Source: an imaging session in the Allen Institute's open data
# When this mouse runs, its eye moves, and different V1 cells take over the picture

Running is usually described as a volume control on mouse visual cortex: the same cells answer the same pictures, more strongly. In the mouse described here, running also changed which cells answered. A neuron in primary visual cortex (V1) could be faithful to one photograph during runs and prefer another during rests. Much of the explanation lies in the eye, which jumped to one position as a run began and jumped back as it ended. Two areas downstream of V1 were less disturbed by the jump. In a third, half the cells gave no detectable response to the screen, while single neurons marked the eye movement or the end of the run.

## The circuit and the experiment

Each excitatory neuron in V1 reads a small patch of the retina, its receptive field. V1 feeds a ring of higher areas whose cells pool over larger patches. The lateromedial area (LM) and anterolateral area (AL) lie on its outer side. The anteromedial area (AM) stands higher in the hierarchy and borders parietal cortex. All of these areas also receive signals about movement and arousal.

In this Allen Institute session, 521 excitatory neurons carrying the calcium indicator GCaMP6f were imaged together, about 11 times a second, in a five-month-old female mouse. There were 123 cells in upper V1, 183 µm below the surface, and 112 in deeper V1, at 283 µm. LM and AL each gave 115 cells at 279 µm, and AM gave 56 at 185 µm. "Activity" below means firing inferred from calcium.

The mouse had been trained to lick for water when a picture changed. On this day the spout was withdrawn, and it simply watched, head fixed, free to run on a disc. The eight photographs belonged to a set it had met in only one earlier session. For an hour, a picture flashed for a quarter of a second every three quarters of a second, with grey in between. The picture changed 358 times, and 185 flashes were omitted. Five minutes of grey came before and after, and a short repeated film ended the session. Upper V1 activity peaked about 0.15 s after each flash began, and 399 of the 521 cells distinguished among the pictures.

All measurements below come from this one session. Results from other work are marked as such.

## 1. V1 cells prefer different pictures during running and rest

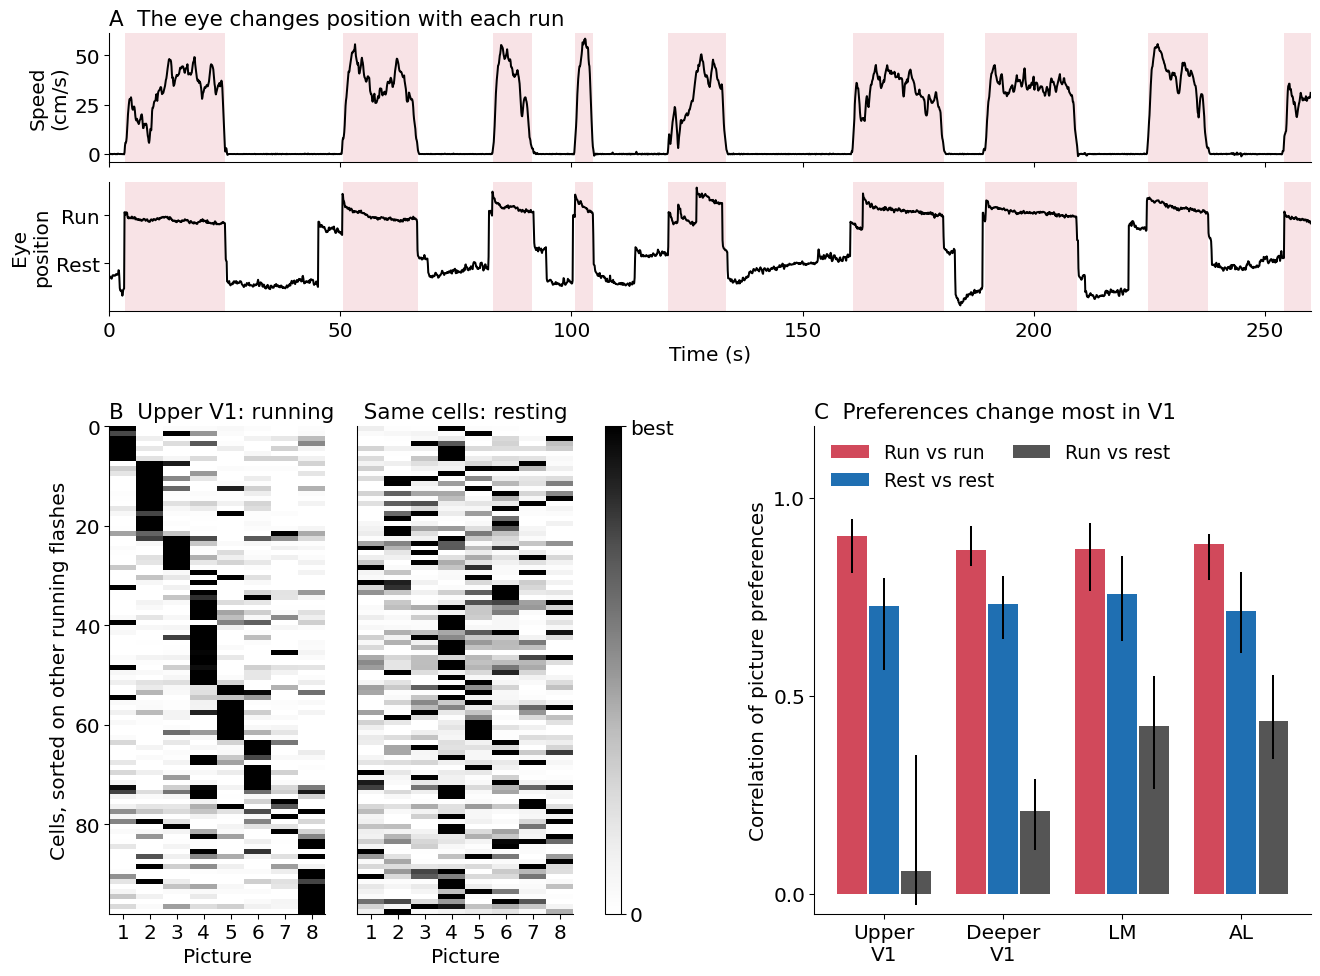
The mouse ran for 47% of the session, in 187 bouts that typically lasted 10 s, at about 33 cm/s. Its eye followed the same schedule (panel A). A quick sideways eye movement, or saccade, came within a second of 86% of clear starts, against 11% expected by chance. A saccade the other way accompanied 92% of clear stops. The running and resting positions lay about 6% of the eye's width apart, very roughly 10 degrees for a typical mouse eye. A similar shift occurred in front of a blank screen.

Running raised activity 1.5 to 1.9 times in V1, LM and AL, in line with earlier work on V1 (Niell and Stryker, 2010), but did not raise it in AM. A pure increase in gain would leave each cell's ranking of the pictures intact. Instead the ranking changed (panel B).

For the median picture-selective cell in upper V1, the responses to the eight pictures correlated at 0.90 between separate periods of running, and at 0.73 between separate periods of rest. Between running and rest the correlation was 0.06, with a 95% interval of −0.03 to 0.34; raw fluorescence gave about 0.2. It was 0.21 in deeper V1, 0.42 in LM and 0.44 in AL, although those populations were about as consistent within each state (panel C).

The change was more than cells falling quiet at rest. Of 79 V1 cells with a repeatable favourite picture in each state, only 23 had the same favourite in both. In LM and AL, 36 of 68 did.

The brain moves slightly during running, but cells slipping out of focus are an unlikely cause. V1 cells whose baseline brightness changed by less than 2% switched preferences just as much as the rest.

## 2. Eye position explains much of the switch in V1

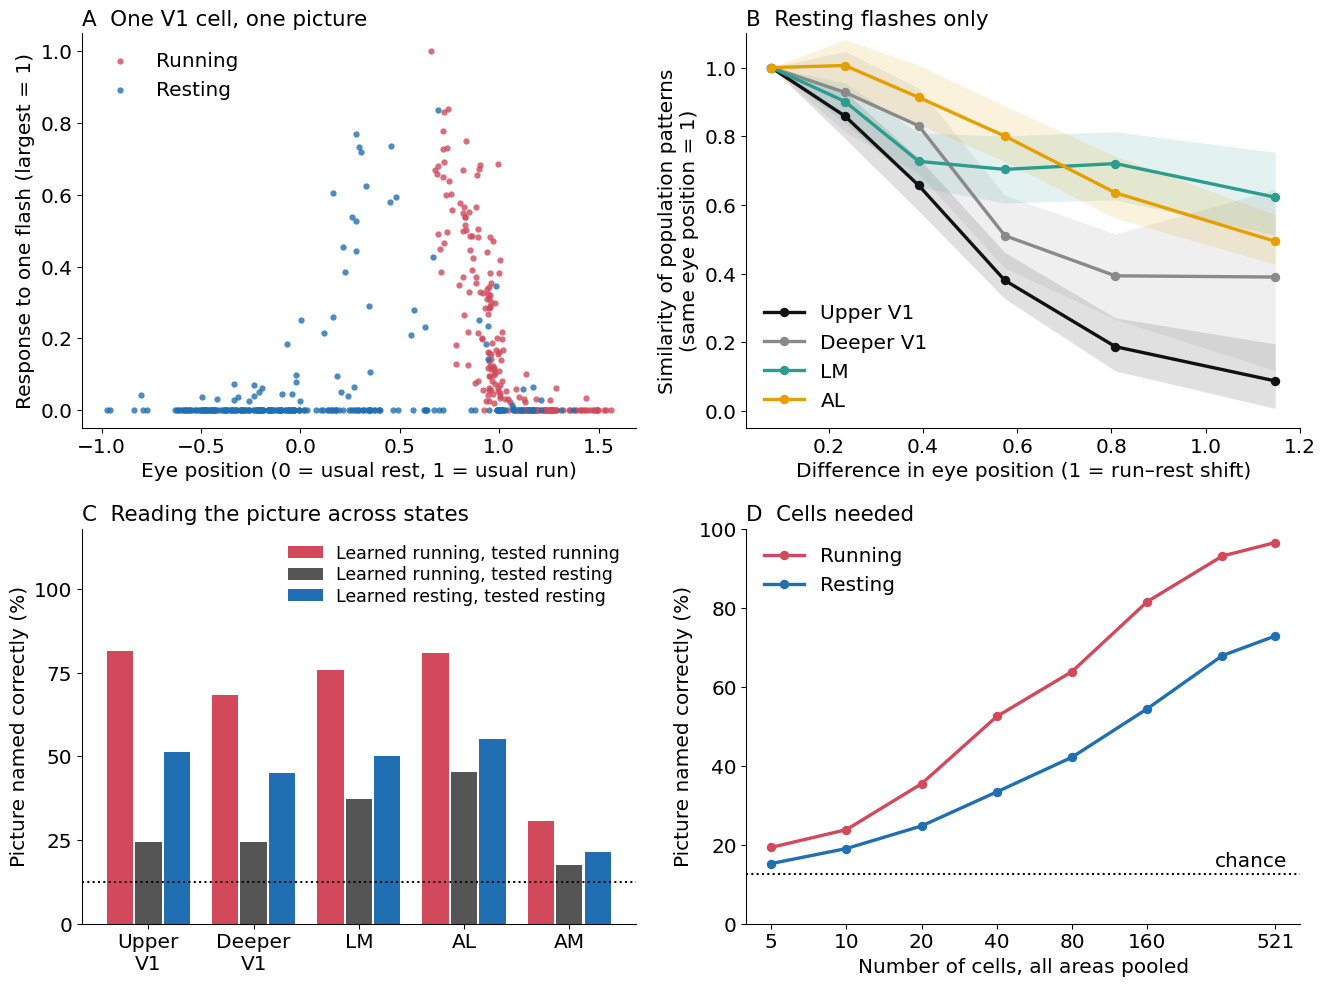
The eye also wandered within runs and within rests, which allows its effect to be separated from that of the legs. One strongly responsive V1 cell answered its picture only over a limited band of eye positions, whether the mouse ran or sat (panel A). During running, a shift of about a third of the usual jump took it from its largest responses to near silence.

The population behaved in the same way (panel B). In the resting mouse, two flashes of one picture evoked similar patterns in upper V1 if the eye was in the same place. When eye position differed by a little over one full jump, only about 9% of that picture-specific similarity remained, and at most about a fifth. LM kept 62% and AL 49%. Deeper V1 kept 39%, a figure so uncertain that it may have done no better than upper V1. Within running, upper and deeper V1 kept 17% and 22%, LM 74% and AL 47%. The eye alone could therefore produce a change as large as the one between states.

Other explanations did worse. During running, picture identity predicted 22% of the pooled flash-to-flash variance of selective upper V1 cells, on flashes not used to make the prediction. Knowing eye position raised this to 32%. A few strongly responding cells supplied most of that improvement, and for the average cell the rise was from 6% to 8%. Speed, pupil size, brain displacement and time in the session each added almost nothing.

When the resting mouse happened to hold its eye in the running position, the upper V1 pattern became about ten times more like the running pattern. It reached about three quarters of the similarity between two matched resting flashes, and about 90% outside two long, probably drowsy spells with a small pupil. Yet the eye was not the whole story. In LM and AL, matching the eye did little to make the two states more alike, and running predicted responses slightly better than eye position did. The increase in overall activity during running also survived at matched eye positions.

Two mechanisms probably act together. Running raises the gain of the circuit, while the eye movement slides a different piece of each photograph into each receptive field. In anaesthetised mice, receptive fields measure about 9 degrees in V1 and 12 in LM, and grow further up the hierarchy (D'Souza and colleagues, 2022). A jump of this size could replace most of what a V1 cell sees. Cells that pool over more space should tolerate it better. Receptive fields were not mapped here, so this remains an inference.

## 3. A readout of V1 learned during running largely fails at rest

The picture code was spread thinly over many cells (panel D above). During running, a weighted sum of 40 randomly chosen cells identified the picture from a single flash 52% of the time, where guessing gives 12.5%. With 160 cells it reached 82%, and with all 521 it reached 96%. At rest the same numbers of cells gave 33%, 54% and 73%. Whether the mouse was running could itself be read with 74% accuracy from 40 cells and 95% from all.

Upper V1 and AL were equally informative during running, each scoring 81%. They differed when the same readout was applied at rest (panel C). Upper V1 fell to 24%, although a readout learned at rest scored 51%. Deeper V1, at the same depth as AL, fell to the same level. AL fell to 45%, not far below its own resting score of 55%. Transfer from rest to running was easier, but AL again did better than upper V1, at 69% against 38%.

The two codes did not conflict. A single readout of all the cells, learned from both states, scored 98% during running and 76% at rest. A downstream neuron could thus recognise a picture at both eye positions simply by collecting input from both sets of cells. Such pooling is a plausible source of the greater tolerance in LM and AL.

## 4. A saccade can make a repeated picture new again to upper V1

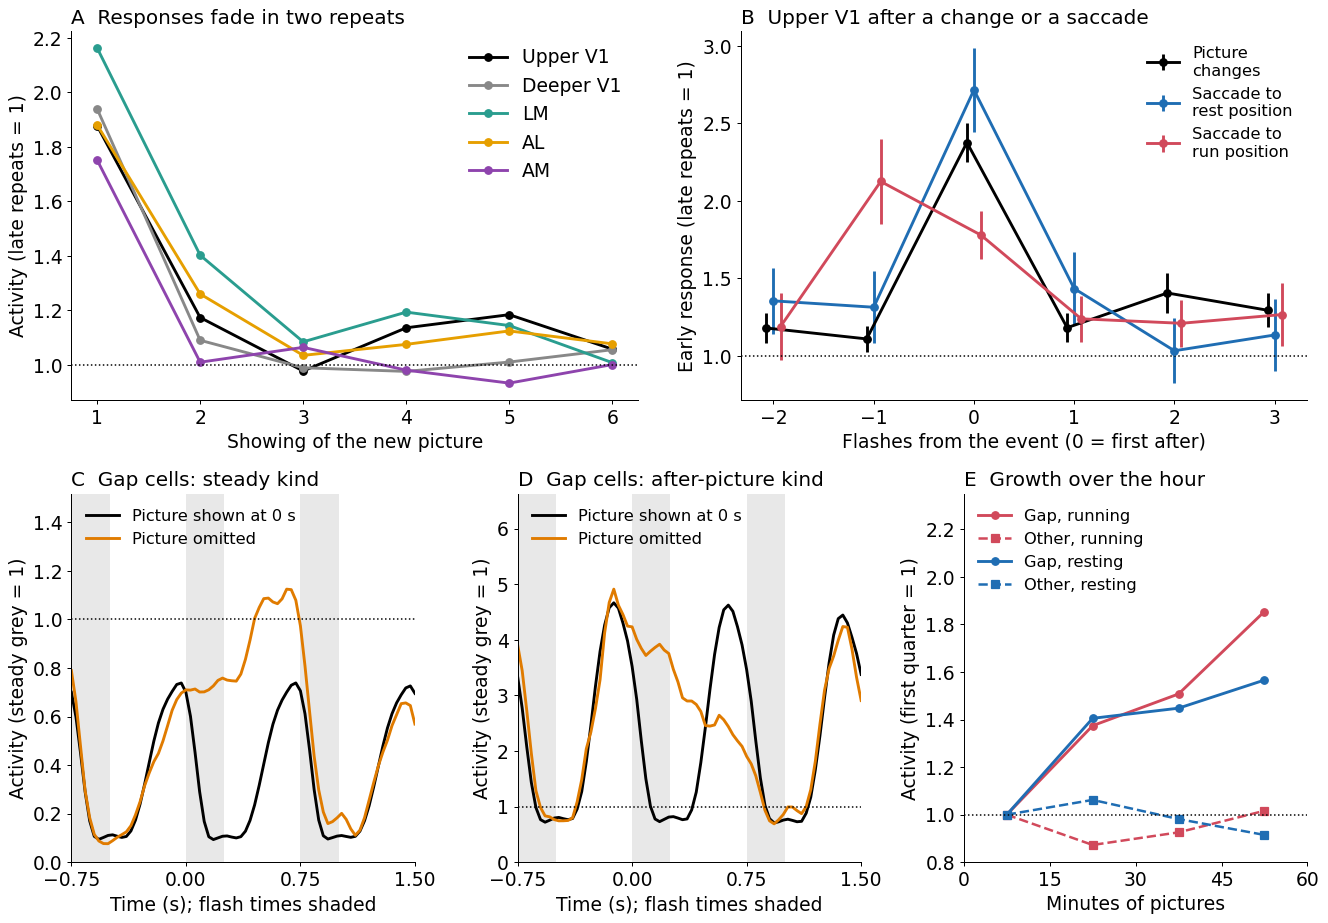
All five populations adapted quickly (panel A). The first flash of a changed picture evoked 1.8 to 2.2 times the activity of late repeats, and the excess was nearly gone by the third flash, 1.5 s later. One omitted flash allowed partial recovery: the next response in upper V1 was 1.4 times the usual size. The advantage of a changed picture lasted through the hour, slipping only from 2.0 to 1.8 across all cells. It needed neither licking nor reward.

The eye supplied a natural test of what adapts. On 92 occasions it jumped towards the resting position in the grey interval before a repeated picture. The early response of upper V1 to that unchanged picture rose to 2.7 times the adapted level, with a 95% interval of 2.2 to 3.3. A real change of picture gave 2.4 (panel B). Both effects had largely faded by the following flash. Many of these saccades came as a run ended, but those far from a stop gave 2.9, and stops without a saccade only 1.2.

The extra activity came mostly from cells that preferred that picture at the new eye position. Similar saccades on a blank screen left upper V1 at only 0.45 of the adapted level, so the movement alone did not supply it. The effect was clear in only one direction. Saccades towards the running position were followed by a response of 1.8, but activity had already reached 2.1 on the flash before. The deeper populations, LM above all, were active after saccades even on a blank screen, so the test is less telling there.

The likely mechanism is adaptation of the particular cells and synapses just used. A new picture recruits rested ones, and so does an old picture on a new part of the retina. The size of the upper V1 response could not, by itself, tell the mouse whether the world had changed or its eye had moved.

## 5. Deeper cells fill the gaps between pictures, in two ways

Sixty-six cells were most active in the last part of the grey interval. These gap cells made up 18% of the three deeper populations (60 of 342) but only 3% of the two upper ones (6 of 179). The contrast held within V1, with 24 in the deeper population and 5 in the upper. As a group they were busy, supplying about 42% of all activity during the picture hour in both deeper V1 and AL. Their gap activity was 3.3 times greater during running, and they supplied more than half of the extra activity that running brought to each deeper population.

Activity that climbs before each flash looks like anticipation, but the long grey periods suggest simpler causes. The cells ranged between two kinds. About half, including a few very active ones, were also active on a steady grey screen (panel C above). During running, each picture pushed them below a fifth of that level, and by the end of the gap they had recovered to about 70%. When a flash was omitted, they went on to regain their steady level.

The other half needed a picture to set them off (panel D above). They were quiet on steady grey and during the flash, then rose to about four times their grey-screen level after the picture disappeared. When the next flash was omitted, this activity ebbed, falling by nearly half over the extra three quarters of a second. Neither group gave a burst at the moment the missing picture was due.

This was enough to give AL an apparent omission response. Its total activity during an omission was 1.5 times that during a late repeat. Without the gap cells, the ratio was 0.6.

The first kind probably has a steady drive that running strengthens and that each picture interrupts through local inhibition. The second looks like a slow rebound or a response to the picture's disappearance, although a fixed rhythm of flashes cannot rule out anticipation. What had been shown mattered, since 59 of the 66 cells distinguished among pictures.

Electrical recordings in this task likewise found that visual cortex ramps through omissions without a response timed to them, and that cells suppressed by pictures are commoner in deeper layers (Nitzan and Buzsáki, 2025). Another study, with familiar pictures, found such ramps common in one class of inhibitory neuron, the VIP cells, and rare in upper-layer excitatory cells (Garrett and colleagues, 2020). In this mouse's V1, gap cells became about five times more frequent over 100 µm of depth.

## 6. Gap activity grows over the hour

From the first quarter of the hour to the last, the gap cells' activity between pictures rose 1.9 times during running and 1.6 times at rest (panel E above). The remaining cells ended at 1.0 and 0.9 of their starting levels. A general change in brightness or excitability would not separate the groups in this way.

The growth was uneven. During running, 42 of the 66 cells increased, two of them supplied nearly half of the net rise, and the gap cells of LM as a group did not grow. The pupil, measured during runs, also widened by about 11% over the hour, a sign of increasing arousal. Allowing for pupil size, speed and eye position left the growth in summed activity standing in both states. With every cell weighted equally, however, it survived only at rest.

Nitzan and Buzsáki also saw omission activity increase through a session. Here the growth did not need a picture on the screen. The gap cells were more active in the closing five minutes of grey than in the opening five, by 1.3 times during running and 1.7 times at rest. This points to a slow rise in their background drive, perhaps from changing arousal, more than to a change in how each picture affects them.

## 7. Half of the AM cells show no clear visual response, and some mark movements

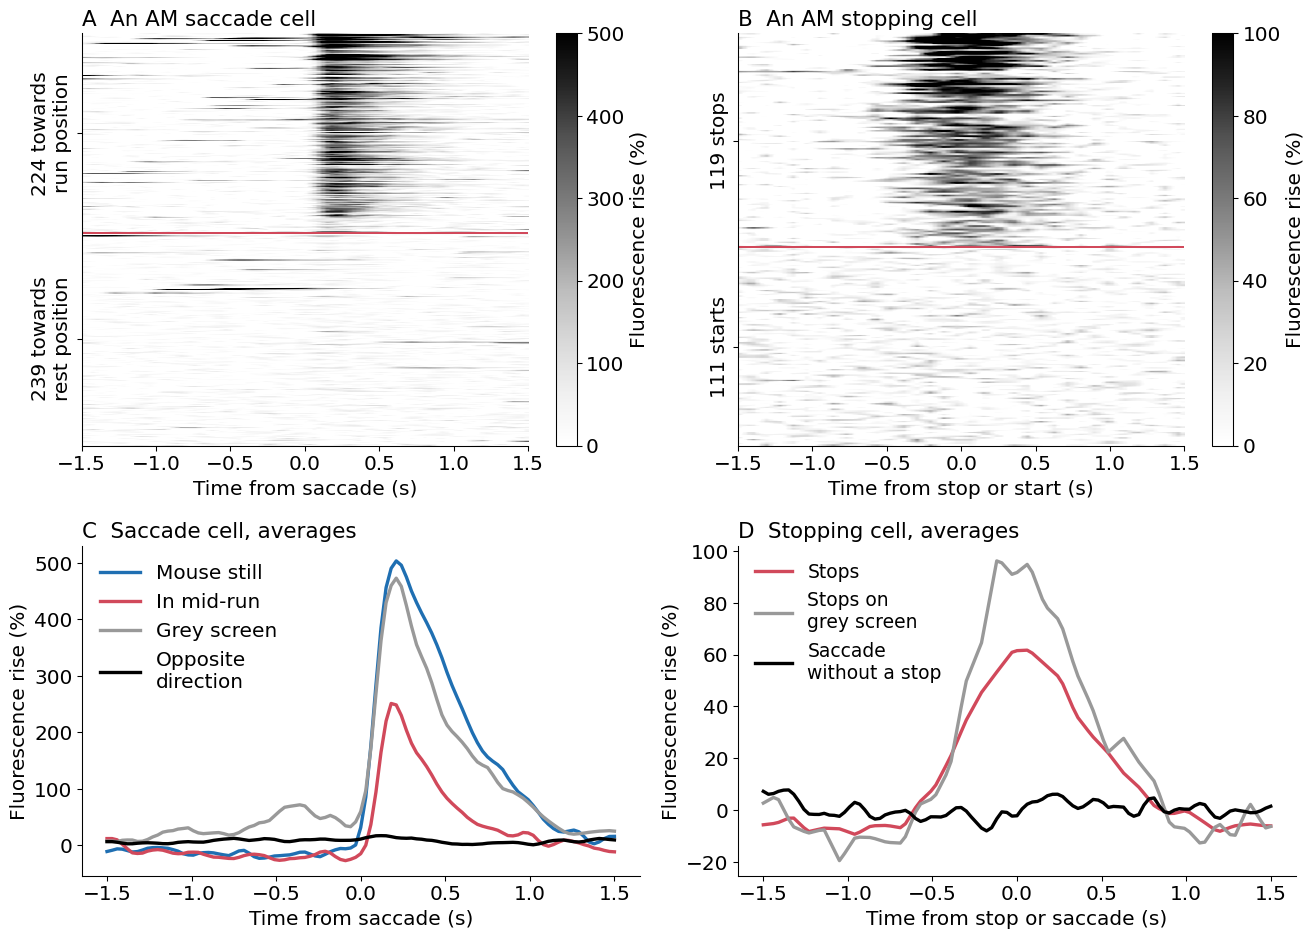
In V1, LM and AL, only 27 of 465 cells (6%) showed no detectable response to either the flashes or the film. In AM, 29 of 56 (52%) showed none. Unresponsive cells were quiet but not silent, with a median of 0.9 calcium events a minute against 2.3 in the others. Weak responses are easily missed in quiet cells, but AM stood out even among equally active ones. Across all areas, 16 of the unresponsive cells had activity tied to running or saccades. Two of these, both in AM, were remarkably reliable.

The first was a saccade cell (panels A and C). It responded to 190 of 224 saccades towards the running position and to only 10 of 239 in the other direction. Its fluorescence typically rose by about 260%, reaching half its peak about 90 ms after the saccade, whereas flashes left only a ripple of about 7%. It answered 25 of 26 such saccades when the mouse was still, and 26 of 32 on the grey screen. It answered only 1 of 37 running starts that lacked such a saccade.

The second was a stopping cell (panels B and D). It responded at 107 of 119 stops, including 12 of 13 on the grey screen, but at only 2 of 111 starts. It responded to just 1 of 30 return saccades made without a stop, and to a fifth of the slowdowns that did not end a run. Its signal was half grown 0.3 s before the disc came to rest. The mouse was already slowing by then, so the cell may report braking and need not command it. Two other AM cells showed weaker versions of this pattern. In both example cells the signal far exceeded that of the surrounding tissue.

Activity after saccades was not confined to AM. It rose in 107 of the 521 cells, and in only 13 of those for both directions, although many of these saccades coincided with starts or stops. Other work has shown that the pulvinar, a nucleus of the thalamus, sends V1 a direction-specific saccade signal that persists without retinal input (Miura and Scanziani, 2022). A similar input could drive the AM saccade cell. A visual contribution is also possible, because the screen's edges sweep across the retina even when it is grey. The cell's response also shrank to about a third during the film, so what was on the screen did seem to matter.

## What carries beyond this mouse

The strength of the switch in V1 depended on this animal's habit of tying gaze to running, and another mouse might show much less. Each higher area was sampled in one small patch at one depth. AM's patch may have faced a poorly stimulated part of the screen, and two striking cells do not define an area.

Within those limits, the session shows one act, starting or ending a run, reaching visual cortex in three ways. It changes the gain of the cells, it moves the picture across their receptive fields, and it evokes brief signals that mark the movement. In upper V1, much of what looked like a change of brain state was probably a change in what the cells were looking at.

